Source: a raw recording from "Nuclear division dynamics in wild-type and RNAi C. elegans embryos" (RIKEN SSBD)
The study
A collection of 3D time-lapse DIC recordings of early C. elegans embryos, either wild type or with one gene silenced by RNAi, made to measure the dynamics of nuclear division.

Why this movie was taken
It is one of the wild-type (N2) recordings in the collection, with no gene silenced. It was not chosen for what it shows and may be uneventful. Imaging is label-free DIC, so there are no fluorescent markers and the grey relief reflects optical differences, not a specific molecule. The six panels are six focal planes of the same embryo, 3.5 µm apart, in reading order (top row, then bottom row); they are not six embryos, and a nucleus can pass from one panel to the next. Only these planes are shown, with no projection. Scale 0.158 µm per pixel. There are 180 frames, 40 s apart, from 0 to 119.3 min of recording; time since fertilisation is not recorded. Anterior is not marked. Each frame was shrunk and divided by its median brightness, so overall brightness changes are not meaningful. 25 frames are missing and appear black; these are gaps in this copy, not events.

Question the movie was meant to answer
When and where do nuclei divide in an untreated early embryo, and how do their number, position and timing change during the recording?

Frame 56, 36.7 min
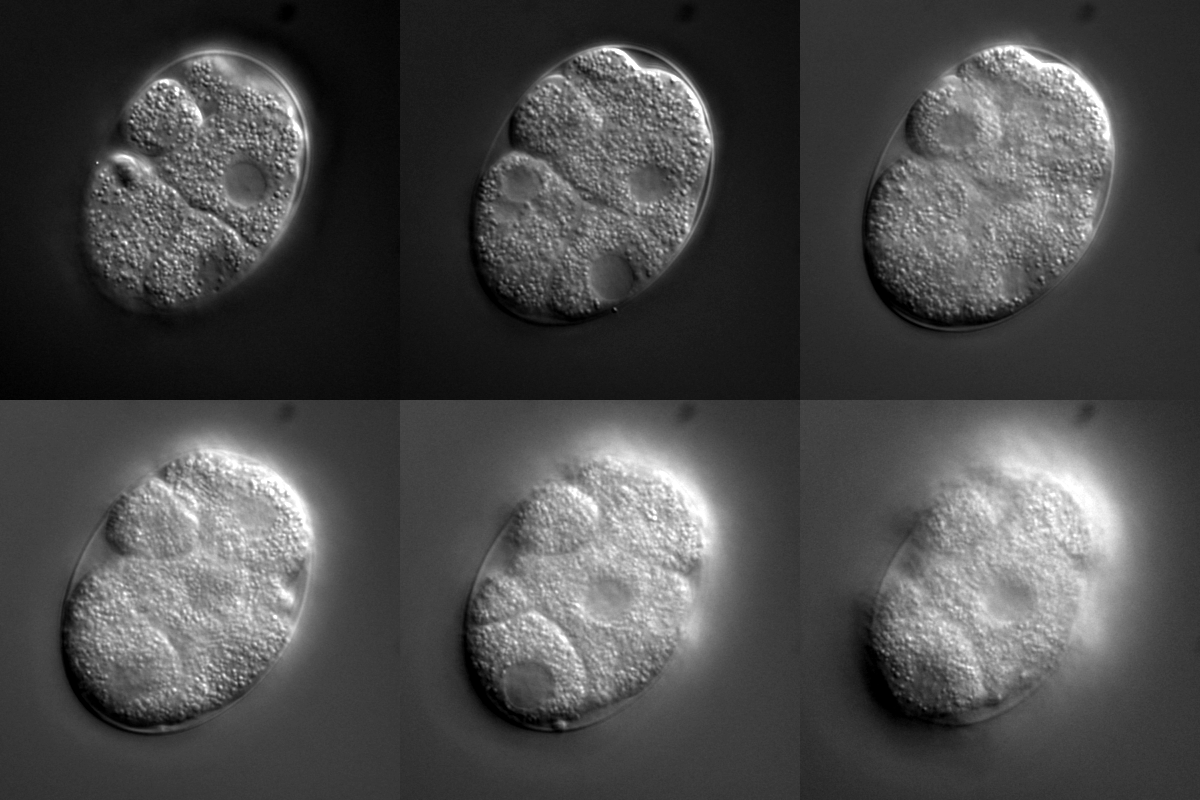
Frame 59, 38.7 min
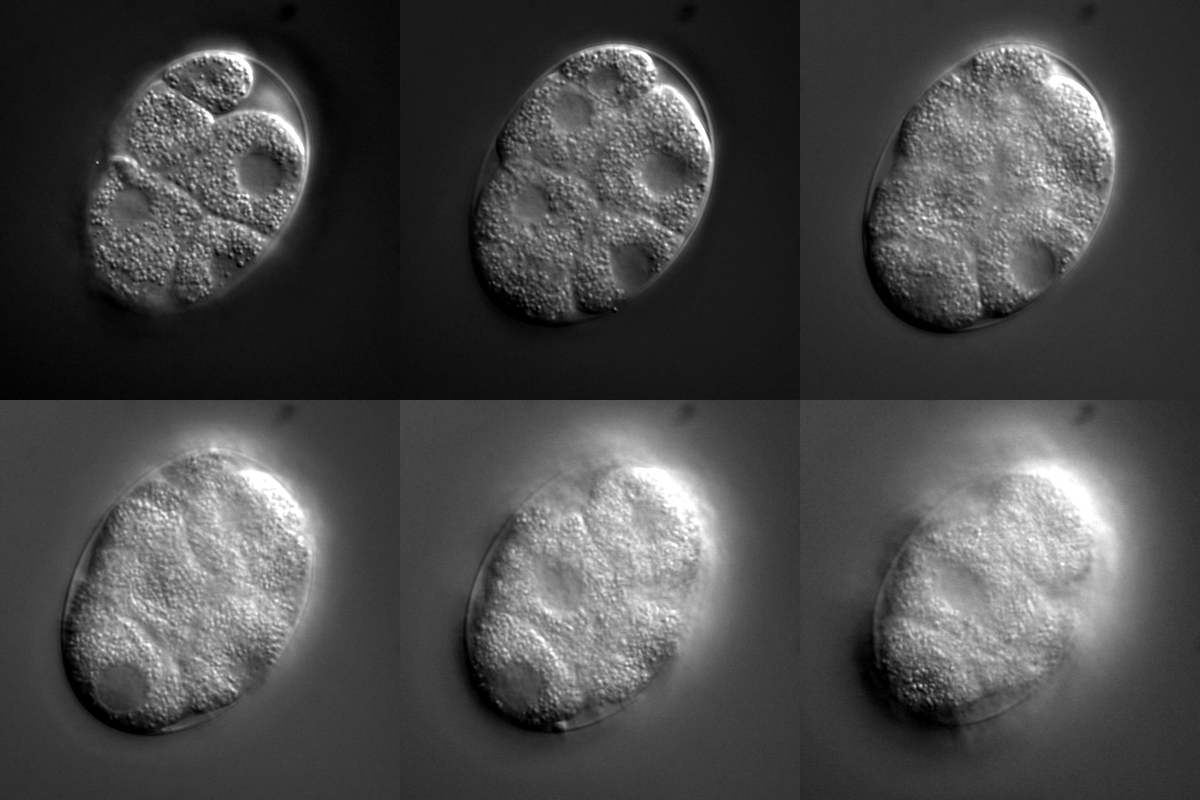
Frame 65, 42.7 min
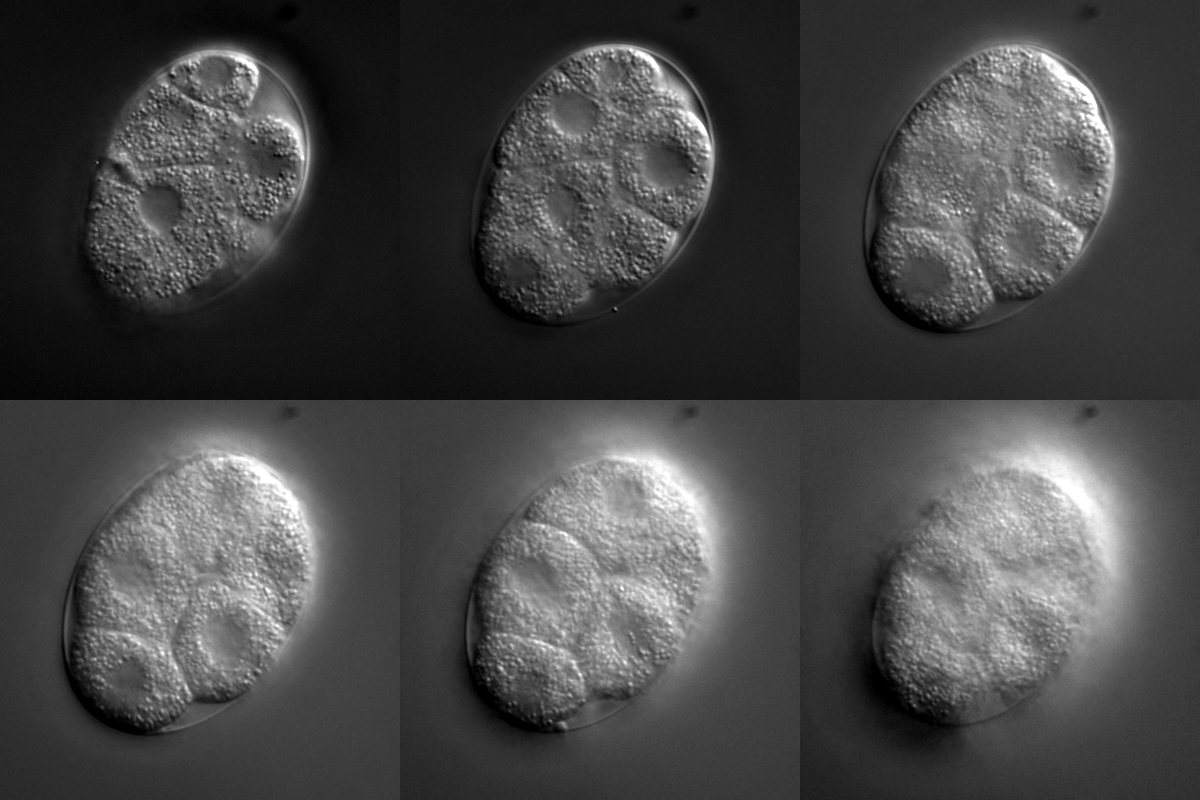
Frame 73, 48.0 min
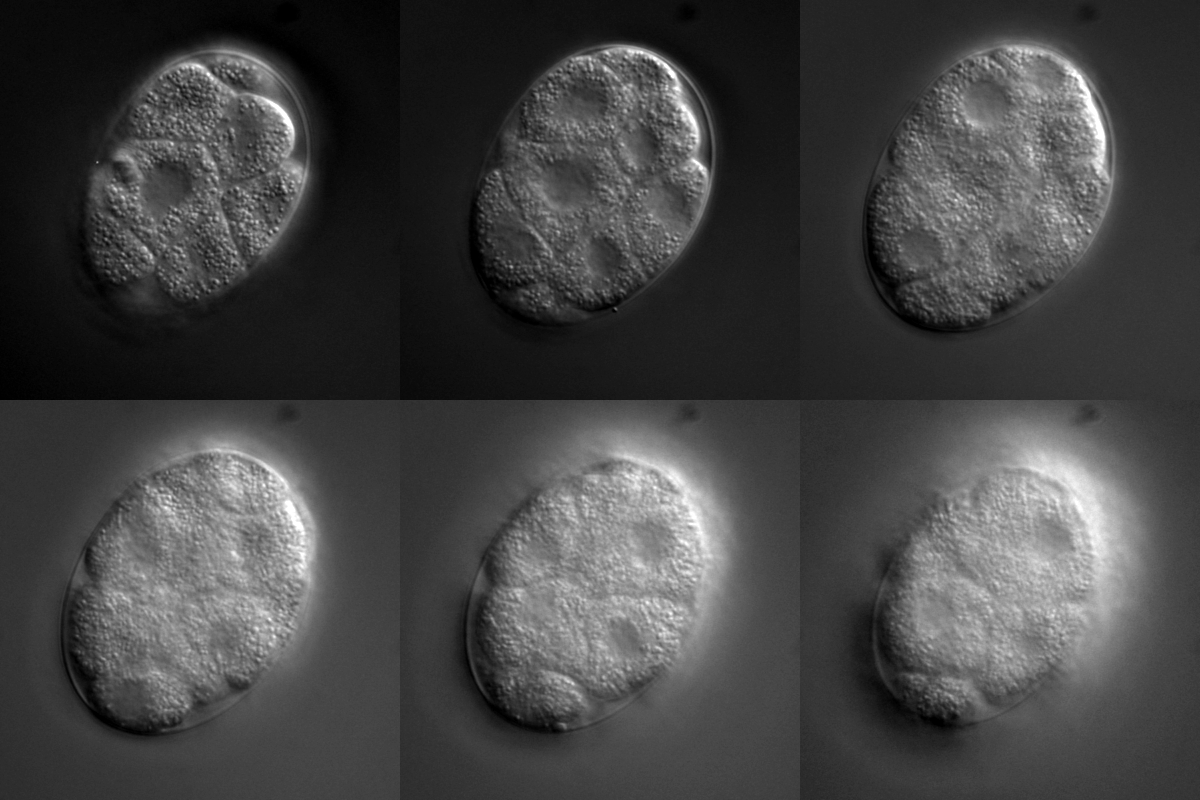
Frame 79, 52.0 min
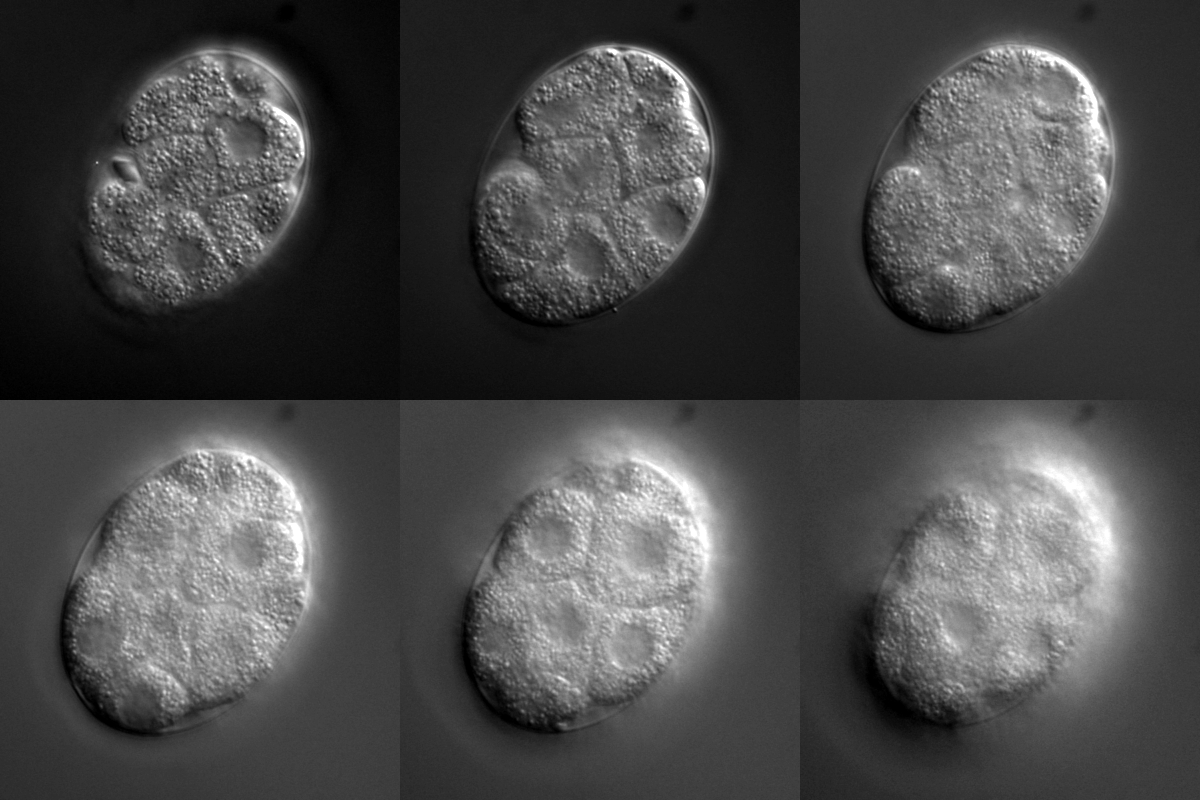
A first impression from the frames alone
The blastomeres appear to roll together around the long axis, turning the ventral side toward the viewer. At 36.7 min E's nucleus is near the ventral margin in about the third and fourth planes. By 38.7-44 min a nucleus consistent with E is in the second plane and further from that margin, and MS's nucleus moves inward in the shallowest plane. Over the same minutes the deep ABp daughter's nucleus moves the opposite way, toward the ventral edge, in the fifth plane. Shallow cells moving dorsally while deep cells move ventrally is what a roll about the long axis would produce. The notes describe these as separate local events (ABpl migration, exchange of the ABa daughters, spreading of MS). A roll would link them. It would also explain why E ingression later appears as sinking through depth, although ventral was a lateral edge at the four-cell stage. Chiral rearrangement of AB cells and turning of mounted embryos are known from other work. Whether this one is an active chiral flow, a passive response to confinement or several local movements is inference. Nuclei that kept their plane during 38.7-42.7 min argue against a fully rigid rotation.

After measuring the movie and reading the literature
Eight-cell worm embryos twist around their long axis
Just after the eight-cell stage, cells of this worm embryo shift around the head-to-tail axis, led by one left-side cell; all four wild-type embryos measured turn with the same handedness, although movement shared beyond that one cell is clear in only two, and this fits a known step in setting up left and right.

Limits first. The decisive tests (blocking ABpl or cortical flow, uncompressed mounting, an embryo in which the roll should be absent) cannot be run here. Movement shared beyond ABpl is clear in 2 of 4 embryos, borderline in one and unresolved in one.

At the 4-cell stage this embryo lies on its side: anterior lower left, ventral left, right side toward the viewer (identities inferred from the diamond, division order and known spindle skew). After ABa, ABp and EMS divide, the reader thought the cells roll together about the long axis. Tracking supports this, with corrections.

Between 34.7 and 42.0 min ABpl, deep in the stack, moves 13.5 um ventrally. Shallow MS moves 5.1 um dorsally, dorsal ABar sinks 7.2 um, and ABal and E each rise 3.5 um. A single roll of 41 degrees explains 71% of the movement, against p=0.0014 when displacements are shuffled. The refractile body stayed within 0.27 um in plane, so the shell probably did not turn, though this rests on one mark. Nuclei at the 4-cell stage show no comparable roll in three movies.

It is not rigid. ABpl turns 70 degrees, ABar and MS about 45, E 20, ABpr 16, ABal 4. Without ABpl the others still roll 28 degrees (p=0.008). E changes plane but barely leaves its lateral position, against the reader. The roll is essentially complete by 42 min, earlier than the window given.

The other wild-type recordings test handedness. Two embryos lie right side up, two left side up. In 4 of 4 the left side goes ventral: 41, 38, 32 and 43 degrees. That agreement has a 1 in 8 chance probability. Without ABpl, other4 keeps 33 degrees (p=0.008), other3 19 (p=0.050) and other2 17 (p=0.17); several short windows are not significant alone.

This matches a published event. Chiral morphogenesis is described as a rotational rearrangement of invariant directionality in which ABpl moves ventrally (PMC6776615; also PMC5104503). It follows chiral division skews of ABa and ABp (PMC4269833; PMC7394549). Pohl and Bao 2010 was not openly available, so it may already give these angles. The dataset record does not mention a roll.

Seen: a handed, non-rigid net rotation led by ABpl in four wild-type embryos. Inferred: that it is the published chiral morphogenesis. Untested: whether active cortical forces drive it, and how much of the movement of MS, ABar and ABal is passive displacement by ABpl. What is left as new is at most a label-free set of angles for a known event.

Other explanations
1) Only ABpl migrates and the rest is unrelated. For: ABpl has the largest raw movement in all four embryos; its shift of the common centre inflates other cells' angles; without ABpl other3 is borderline (19 deg, one-sided p=0.050) and other2 unresolved (17 deg, p=0.17); without ABpl and MS other3 is not significant (17 deg, p=0.25). Against: without ABpl main keeps 28 deg and other4 33 deg (p=0.008 each); without ABpl and MS 27 and 31 deg (p=0.042 each). About 12% as a full explanation.
2) Passive displacement of neighbours as ABpl intercalates. For: non-rigid profile; PMC6776615 says ABpl intercalation into the EMS furrow is needed for its movement. Nothing here tests it. It is a mechanism inside the best explanation and is not excluded.
3) Passive roll into a preferred mounted orientation. For: mounted, probably flattened embryos. Against: it need not share embryonic handedness, yet right-up and left-up embryos turn to opposite faces. Four embryos are few. About 6%; confinement may set the angle.
4) Stage, shell or focus movement. Against: refractile body within 0.27 um in plane (main only); cells at opposite depths move oppositely. Shell roll in the other three movies was not measured. About 1%.
5) Detection or depth error. For: planes 3.5 um apart; nuclei at planes 1 and 6 are clipped, which can hide depth change in ABpl, MS and ABpr. Against: z-scaling 0.7-1.3 gives 37-42 deg in main, jitter interval 30-51. About 1%.

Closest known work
Nearest opened: PMC6776615. It states that chiral morphogenesis, 'a rotational cell rearrangement with invariant directionality', makes the asymmetric midline, and that ABpl moves ventrally, citing Pohl and Bao 2010. Same: stage, leading cell, rotation, fixed direction. Differs: fluorescence study of cortical PAR/myosin; the passages read give no all-nuclei roll angle. Left as possibly new: per-cell roll angles from label-free DIC in four embryos.
PMC2952354, Pohl and Bao 2010 (tried, a check, not openly available): the primary report, known here only through citing papers; it may already give such angles.
PMC5104503 (opened): review saying the 8-cell midline tilts rightward through LR-asymmetric protrusion and migration. Same event.
PMC4269833 (opened): counter-rotating flows skew ABa and ABp at the preceding division. Upstream event.
PMC7394549 (opened): 3D spindle skews, including the LR-DV plane (AB 31.85 deg; mean skews ABa 27.64, ABp 23.98). Related, but measured on dividing cells.
PMC5769634 (opened): says the Fickentscher repulsion model reproduces trajectories to the 12-cell stage, relevant to the passive rival.
PMC10070942 and PMC7972452 (opened): computational alignment and compression effects; no matching roll in the passages returned.

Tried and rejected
Stage motion, or in-plane shift of the refractile body, as the cause in main (rejected). Rigid-body rotation (rejected, residual 3.8 of 7.0 um in main, per-cell angles 4 to 70 deg). A roll continuing to 48 min (no clear rise after frame 64; AB divisions near frame 68 end continuity). Depth-scale artefact (rejected). Drift at the 4-cell stage (none comparable in the 3 movies measured). Bright-dot and shell-edge registration (unstable jumps, not used). A check crashed and a check failed on a library argument; both were rerun (14, 31). Not done: measurement of any RNAi embryo, shell tracking in the other movies, 4-cell control in other2.
Could excerpting have produced it? No projection or averaging was used, but only six planes 3.5 um apart are kept, edge planes clip nuclei, and missing frames break the tracks. This affects angles and could hide depth movement; it cannot easily produce opposite in-plane movements of ABpl and MS, 13.5 and 5.1 um.

